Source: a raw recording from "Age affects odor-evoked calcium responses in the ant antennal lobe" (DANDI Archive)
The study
The authors image odour-evoked calcium in the antennal lobe of living clonal raider ants (Ooceraea biroi) and ask whether odour coding differs between two-week-old, nurse-like ants and two-month-old, forager-like ants. Each ant receives general odorants, alarm pheromones or paraffin oil solvent.

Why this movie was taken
It is one of many recordings, not chosen for what it shows. A 60-day-old worker (clonal line B; ie1-DsRed, ObirOrco-QF2, 15xQUAS-GCaMP6s) is given 48% ethylpyrazine, a general odorant, triggered from 2.4 to 7.4 s. GCaMP6s reports calcium in Orco-positive olfactory sensory axons in the glomeruli. Two-photon, right antennal lobe; up is lateral, right is anterior. Top row: mean of 4 planes 25-70 µm deep; bottom row: mean of 4 planes 85-130 µm deep. Left: fluorescence, contrast set per row. Right: dF/F against the first 3 volumes (dark grey none, brighter a rise, black a fall). 40 volumes, 1.21 s apart, 0-47.18 s; 0.385 µm per pixel. Only 8 of 33 planes are used, so some glomeruli are missed. Planes are aligned in x and y only: depth shifts can give flicker or mottling, and slow dimming can be bleaching.

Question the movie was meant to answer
Does calcium change in the antennal lobe around the odour, and if so where, when and for how long?

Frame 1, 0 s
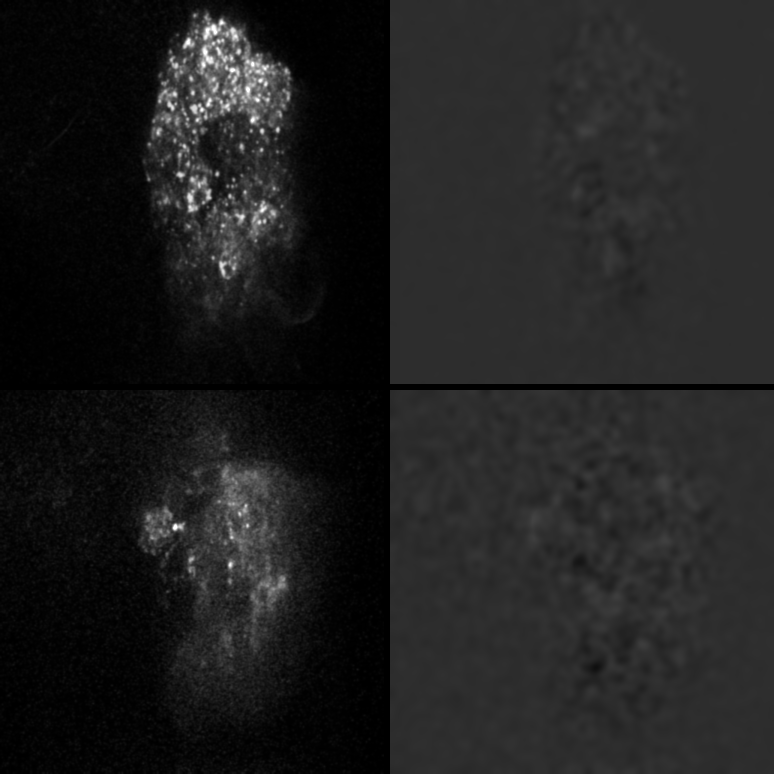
The right antennal lobe is the first olfactory relay in this forager-aged clonal raider ant. Sensory neurons in the antenna, each generally expressing one odorant receptor alongside the co-receptor Orco, send axons here, and axons sharing a receptor converge on one glomerulus, where they synapse onto projection neurons and local interneurons. Those partners carry no GCaMP6s, so the signal reports calcium only in the Orco-positive axons. In insects generally, odorant binding opens the receptor–Orco channel, spikes travel to the lobe, and calcium enters the terminals and drives transmitter release. Ants have several hundred glomeruli, and the experiment asks which of them ethylpyrazine recruits, and for how long.

At 0 s, before the trigger, the axons are at rest. Labelled terminals pack the superficial lobe as dense puncta, richest laterally, surrounding an unlabelled core that is probably a tract or neuropil lacking Orco axons. Deeper, a compact cluster at the posterior edge looks like a single glomerulus, while the rest is dimmer and hazier, partly from light scatter. This resting fluorescence reflects GCaMP6s amount and axon density as well as calcium, so bright does not mean active. Relative to baseline, both depths show only fine mottling, with no glomerulus-shaped rise.

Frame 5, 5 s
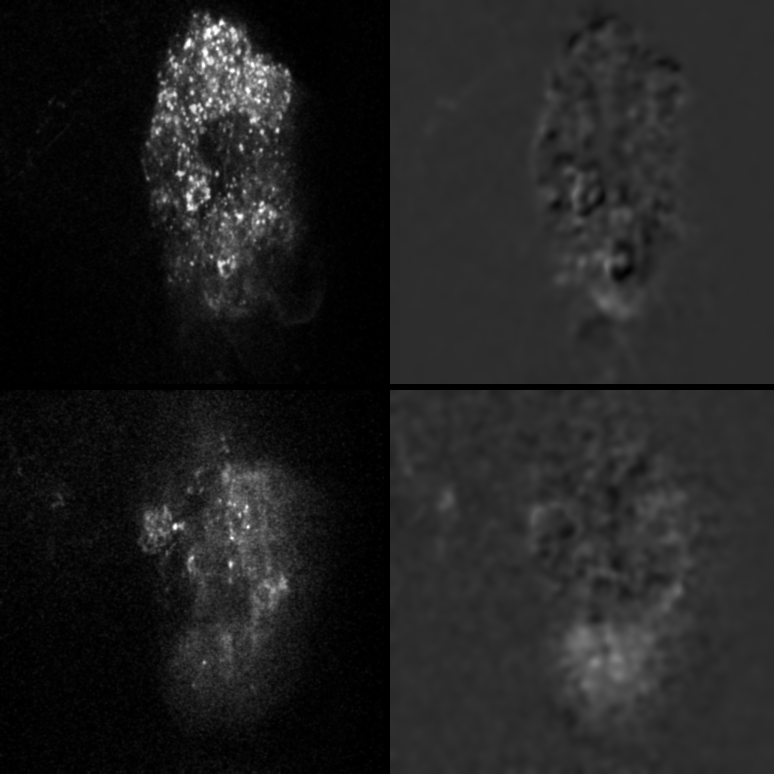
The first sizeable change appears about 2.5 s after the trigger, but it cannot yet be assigned to the odour. At 5 s the medial part of the deep lobe brightens as one broad patch, with a smaller rise at the medial rim of the superficial lobe. At 4 s, already inside the odour window, this region was still at or slightly below baseline. If ethylpyrazine is opening receptor-Orco channels, a rise here would mean calcium entering axon terminals in medial glomeruli, with the lag probably covering odour delivery plus GCaMP6s rise time.

The brain has also moved, however. Terminal clusters at both depths now carry paired bright and dark edges, puncta newly come into view along the medial rim, and fine structures appear posterior to the lobe, where no glomeruli lie. A tilt or depth shift, perhaps from muscle contraction, could therefore explain much of the patch, especially as it is diffuse and a fainter version appeared at 1 s, before the odour. A small lateral patch deep in the lobe at 4 s was gone by 5 s. Sustained, glomerulus-shaped signal would favour calcium.

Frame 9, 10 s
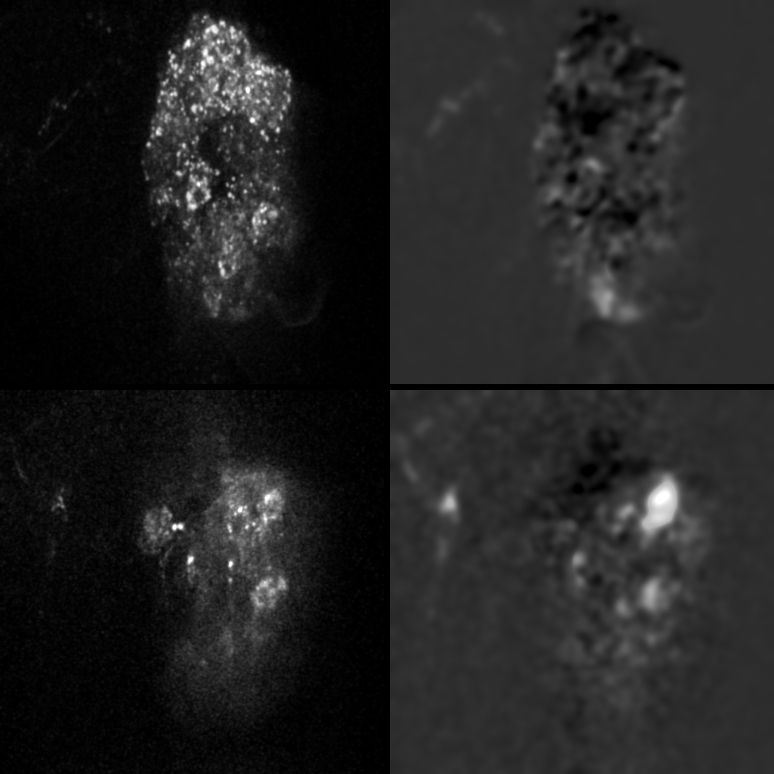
A single deep glomerulus now gives a clear odour response. In the anterior-lateral deep lobe, a compact spot appears at 6 s, about 3.6 s after the trigger, and grows steeply by 7 s. At 10 s it is still climbing, at about three times its resting fluorescence, although the odour window closed at 7.4 s. Puncta brighten at the same place in the fluorescence, as expected if axons sharing one receptor are firing and calcium is entering their terminals. A rise that outlasts the window needs fresh calcium entry, so lingering odour or continued firing fits better than slow GCaMP6s decay alone. A more medial anterior glomerulus follows from 7-8 s and is raised by nearly half at 10 s, a weaker response of the same kind.

Movement continues: much of the superficial lobe and a lateral deep patch fall below baseline at 10 s. Both anterior spots, however, keep growing through this, while structures posterior to the lobe levelled off from about 6-7 s, which favours calcium in the two glomeruli. The broad medial patch seen at 5 s weakened, returned and has now largely faded, so it was probably mostly movement.

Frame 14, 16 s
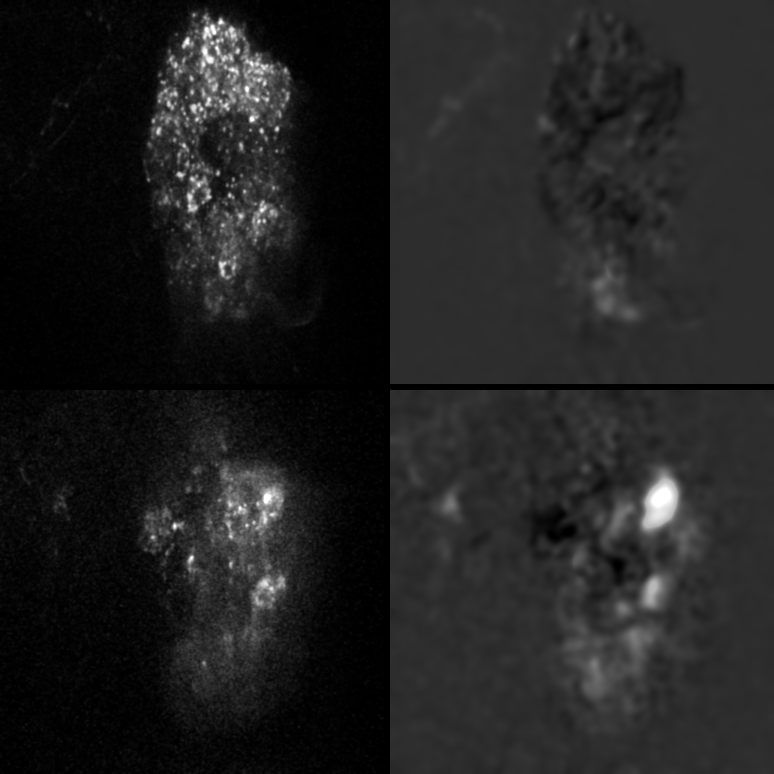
The strongly responding axons in the anterior-lateral deep glomerulus go on gaining calcium until about 12-15 s and then level off, still high at 16 s, more than 8 s after the odour window closed. The spot keeps its place and outline while the structures posterior to the lobe fade and the superficial mottling softens, so movement alone explains it poorly. GCaMP6s usually decays within a few seconds once firing stops, so this late growth and plateau suggest continued calcium entry, probably from lingering ethylpyrazine or prolonged receptor neuron firing; slow calcium clearance may add to it.

The more medial anterior glomerulus reaches its own plateau at about 11 s, roughly 60% above rest, and holds it, which strengthens the case for a second, weaker response, although the rise covers mainly its posterior half and some displacement could contribute. The broad deep medial patch had not gone for good: it returns at 11 s and then fluctuates, still diffuse and ambiguous. At 16 s the compact posterior cluster falls below baseline together with a bright pair of terminals just beside it, more like a depth shift than inhibition. The superficial lobe shows no clear new response.

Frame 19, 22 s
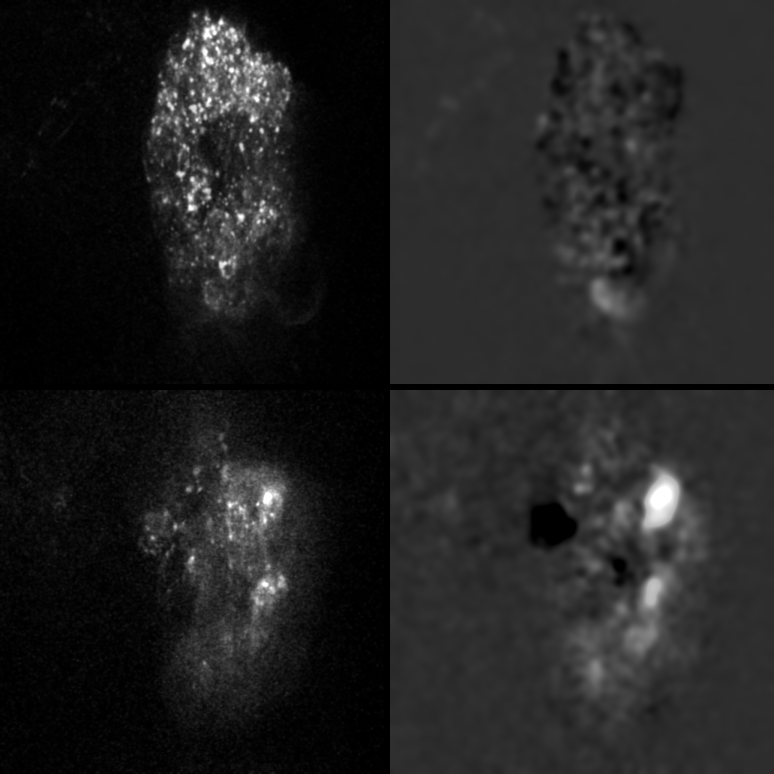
The strongly responding axons in the anterior-lateral deep glomerulus still hold high calcium at 22 s, more than 14 s after the odour window closed, and the weaker anterior glomerulus also holds its plateau. The new development is at the compact posterior glomerulus, where signal falls progressively, from about 18% below rest at 16 s to about 36% below at 22 s; the change scale bottoms out at 25%, so its outline looks uniformly low before the fall has finished.

A glomerulus-wide fall could be a real drop in axonal calcium: ethylpyrazine may suppress spontaneous firing of these neurons, or local interneurons may inhibit their terminals, as GABAergic ones do in flies. The late onset fits neither simply. The bright pair of terminals beside the cluster dims with it, and in an ethanol trial of this ant both dimmed within one volume as the lobe jolted, so terminals sliding out of the imaged depth are the likelier cause.

At 19 s the superficial medial rim drops out of view and the deep medial patch weakens; both recover by 21 s, which suggests movement. The two raised glomeruli persist through this jolt, strengthening the case that they reflect calcium.

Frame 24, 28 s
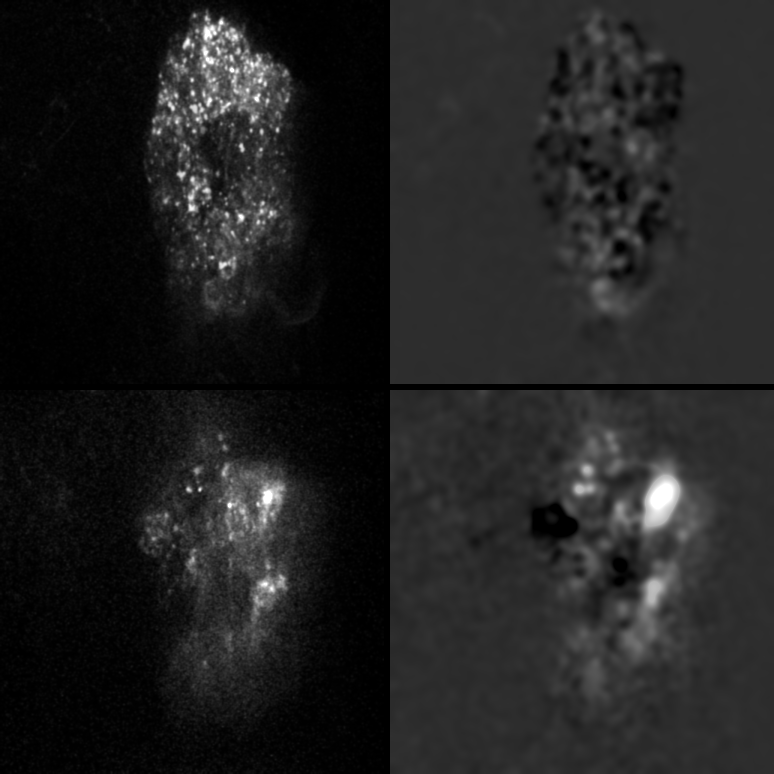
The strongly responding axons in the anterior-lateral deep glomerulus still hold high calcium at 28 s, about 20 s after the odour window closed, with no sign of decay. Continued receptor neuron firing, from lingering ethylpyrazine or slow receptor shut-off, remains the likeliest reason, since a single calcium load should have cleared by now. The weaker anterior glomerulus is equally steady, still about 60% above rest, so its axons too appear to keep receiving calcium.

The posterior glomerulus reaches its lowest level at about 23 s and starts to brighten from 27 s, with a less suppressed centre at 28 s. This does not look like the same axons recovering: the puncta that reappear are arranged differently from those at rest, and the bright pair beside the cluster keeps fading. Different terminals are probably coming into view as the brain moves in depth.

Other parts of the lobe show the same movement. From about 25 s a few lateral puncta sharpen abruptly and then stay bright as separate dots rather than a filled glomerulus, while superficial mottling deepens. The deep medial patch still rises and falls, strong at 27 s and weaker at 28 s, and the medial rim of the superficial lobe fades unevenly, so neither shows a secure response.

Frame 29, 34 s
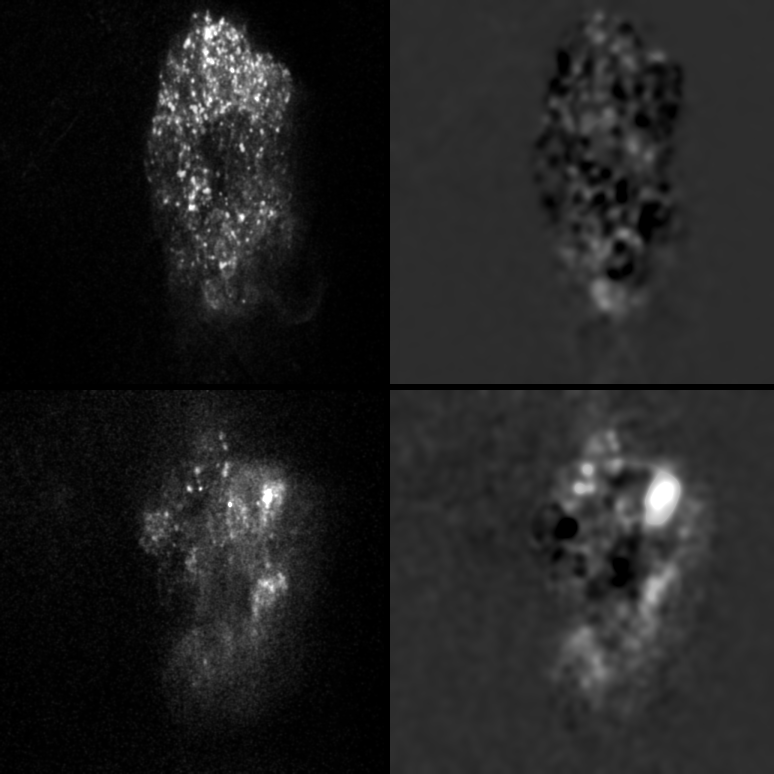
The axons of the anterior-lateral deep glomerulus stay strongly raised at 34 s, about 27 s after the odour window closed, with no visible decay. The centre is saturated on this scale, but the unsaturated parts of the glomerulus hold just as steady, so a hidden slow decline is unlikely. The weaker anterior glomerulus also stays about 60% above rest.

The posterior glomerulus brightens quickly until about 29-30 s, to roughly 15% below rest, and only slowly after that. Its puncta now form a pattern unlike the one at rest, and the small spot left clearly low just anterior to it is where the bright pair of terminals used to be. If suppressed axons were resuming their firing, the original puncta should return; new puncta with a lost pair suit terminals moved out of, and into, the imaged depth. Inhibition is therefore a weak reading of this fall and return.

The medial patch peaks at 31 s, weakens at 33 s and partly returns, still diffuse and probably mostly movement.

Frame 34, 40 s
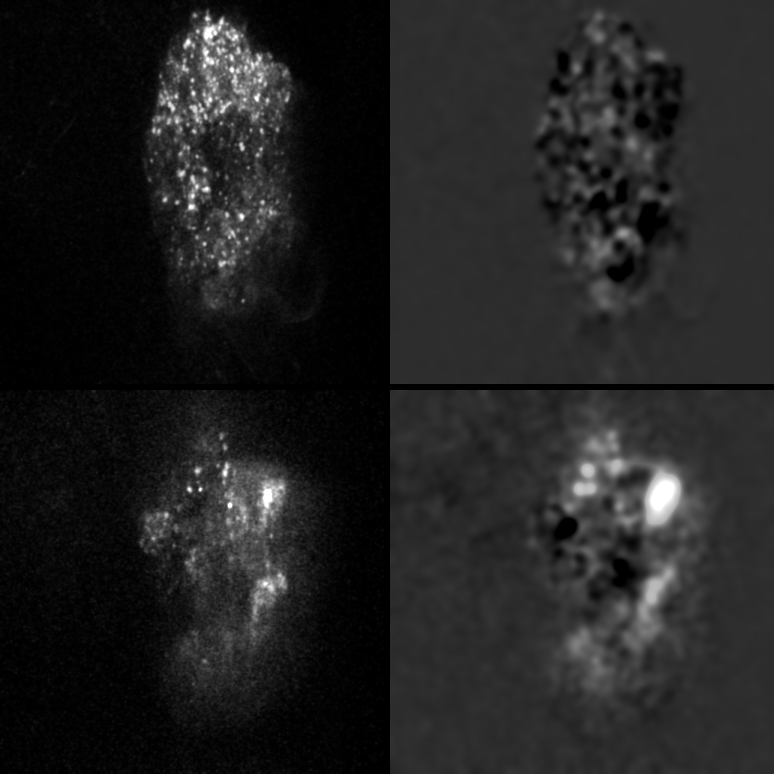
The axons of the anterior-lateral deep glomerulus still show no recovery at 40 s, almost 33 s after the odour window closed: their outline and brightness hold in every volume, and the weaker anterior glomerulus also stays raised. Lingering ethylpyrazine or slow receptor shut-off could keep these neurons firing. A lasting depth shift could also flatten a plateau, and the lateral puncta, which have gone on brightening, show that the lobe sits at a different depth from the start. But both glomeruli rose gradually soon after the odour, and in a repeat trial of this ant the main one stayed high while its terminals kept the same pattern throughout, so depth alone is a poor explanation.

The posterior glomerulus creeps back to within about 10% of rest with its new arrangement of puncta, while the small spot left by the bright pair stays low, which fits displaced terminals better than continuing inhibition. The deep medial patch peaks at 35 s, drops within one volume, partly returns at 38 s and fades again. By 40 s the superficial medial terminals have blurred too, so movement remains the likelier cause.

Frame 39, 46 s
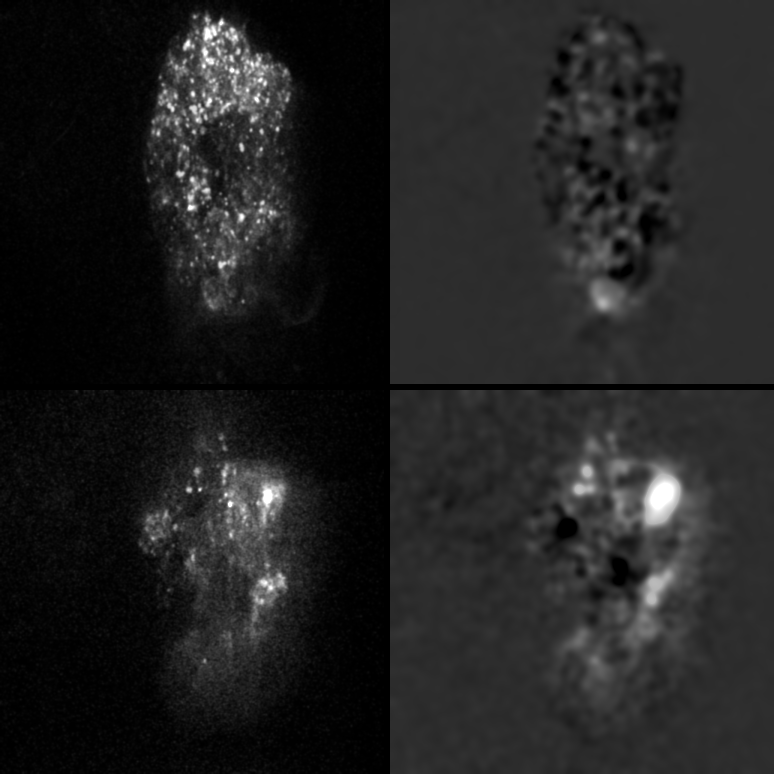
The axons of the anterior-lateral deep glomerulus still hold high calcium at 46 s, almost 39 s after the odour window closed, and they have now passed a useful test. At about 45 s the brain probably moved part-way back toward its starting depth: within one volume the superficial mottling softens, the lateral deep puncta dim, and a ring of terminals sharpens at the superficial medial rim. The main glomerulus keeps its place and brightness through this, in its unsaturated parts too, so a lasting depth shift is an unlikely cause. Persistent receptor neuron firing, probably from lingering ethylpyrazine or slow receptor shut-off, fits better.

The weaker anterior glomerulus passes the same test: its own signal does not drop, and only the faint raised streak extending medially beyond it weakens. That streak is probably displacement, but the glomerulus's rise looks like calcium. The posterior glomerulus behaves differently: as the brain moves back, the bright pair beside it partly reappears and its puncta look more like those at rest, which supports displacement as the cause of its earlier fall. The superficial medial rise also flickered at 41 s, so it is not a secure late response. With the recording nearly over, recovery of the main response has not been seen.

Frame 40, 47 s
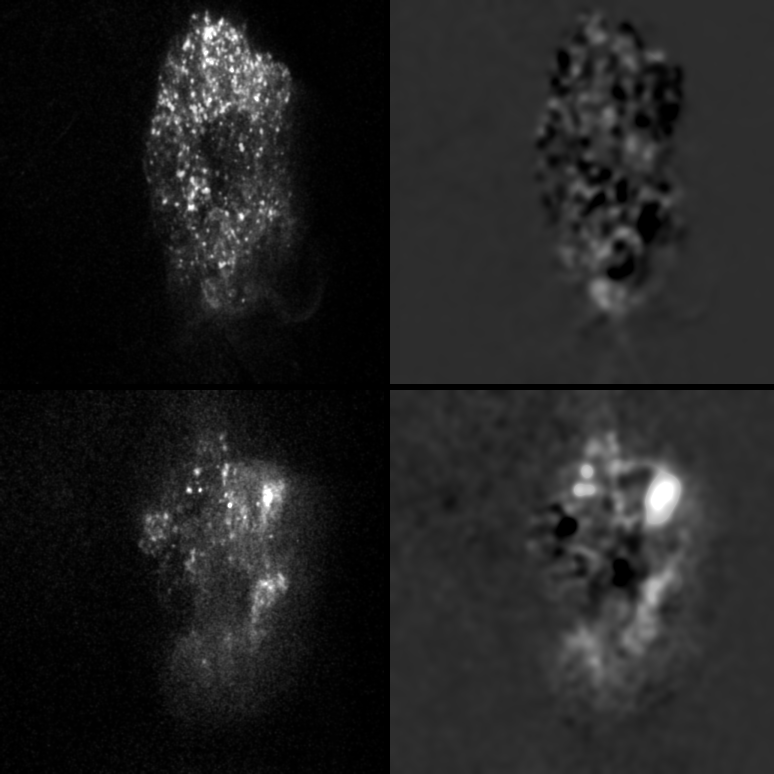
The axons of the anterior-lateral deep glomerulus end the recording with calcium still high, almost 40 s after the odour window closed. The brain probably shifts again in this last volume: the lateral deep puncta regain brightness, the superficial medial rise weakens as its ring of terminals blurs, and the deep medial haze strengthens. The main glomerulus keeps its outline and brightness through this too. In the weaker anterior glomerulus the raised spots smear into a streak running medially beyond its border, yet the glomerulus itself is still about 60% above rest, so I still count it as a second, weaker response. The pair of terminals beside the posterior glomerulus fades again as the brain shifts, as displacement would predict.

This trial therefore supports two activations, one strong and one weak, starting about 3.6 and 5 s after the trigger, building up over several seconds and outlasting the recording. Both recur at the same places and times in a repeat ethylpyrazine trial of this ant, and neither appears in its ethanol trial. Lingering ethylpyrazine or slow receptor shut-off could sustain them, and this movie cannot separate the two. The posterior fall was probably displacement. Without a solvent trial, and with 8 of 33 planes sampled, other responding glomeruli cannot be ruled out.

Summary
In the antennal lobe, axons of sensory neurons that share an odorant receptor converge on one glomerulus. When odour makes them fire, calcium enters their terminals and drives transmitter release, so GCaMP6s here reports input to the lobe, not its output. Before the trigger, both depths were near baseline. The broad medial rise at 5 s came with brain movement, fluctuated afterwards and was absent from a repeat trial, so it was probably mostly displacement. The axons of one anterior-lateral deep glomerulus began to brighten at 6 s, rose steeply by 7 s, were about 70% of the way up at 10 s, levelled off from about 12-15 s at nearly four times resting fluorescence, and stayed high to 47 s. A second, more medial anterior glomerulus rose from 7-8 s to about 60% above rest by 11 s and also stayed raised. Continued receptor neuron firing, from lingering ethylpyrazine or slow receptor shut-off, would explain both. The posterior glomerulus fell from 16 s to a low at 23 s and returned from 27 s with different puncta in view, so that was probably terminals moving through the imaged depth.

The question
Yes for where and when, only partly for how long. Calcium very probably rises in one anterior-lateral deep glomerulus from 6 s, about 3.6 s after the trigger, and more weakly in a second anterior glomerulus from 7-8 s; both last at least to 47 s. The 0 and 10 s frames show the change best; 28, 40 and 47 s show its persistence. Both responses recur with the same timing in a second ethylpyrazine trial of this ant, and similar ones occur in another ant; this ant's ethanol trial shows no comparable rise. Full duration is unknown because recovery was not seen. The dF/F scale saturates in the main glomerulus, but its unsaturated parts show no decline. The medial patches and the posterior fall are not secure, because puncta appeared, blurred or shifted as the brain moved. No solvent trial was seen and only 8 of 33 planes were used, so air flow and other responding glomeruli cannot be excluded; a third ant showed no clear response in these planes.

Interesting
1. The axons of the main glomerulus keep gaining calcium for several seconds after the odour window closes and stay raised almost 40 s, longer than GCaMP6s decay should allow. Odour may linger, or their receptor may shut off slowly: one fly larval receptor stays tonically active for nearly 220 s after one odorant, while two others activated by it do not (PMC4735300). I am confident of the rise and fairly confident of the plateau, because in the repeat trial the terminals kept the same pattern while staying high. In another ant both responses had partly declined by the end. Recording for minutes in full volumes, while measuring odour with a photoionisation detector, would separate these causes.

2. Ethylpyrazine drives two neighbouring anterior glomeruli very unequally, the weaker one about a second later. The second receptor may bind it less well, or inhibition may hold its terminals down. Confidence in the response is fairly high, in either cause low. A dose series, with and without GABA receptor blockers, would test it.

3. The brain moves at about 5 s, within the odour window, in both ethylpyrazine trials of this ant and, more strongly, in its ethanol trial. The ant may be reacting to odour or to the air pulse through muscle contraction. Confidence is low, since similar shifts occur later. Filming antennae and muscles during odour and solvent trials would test it.

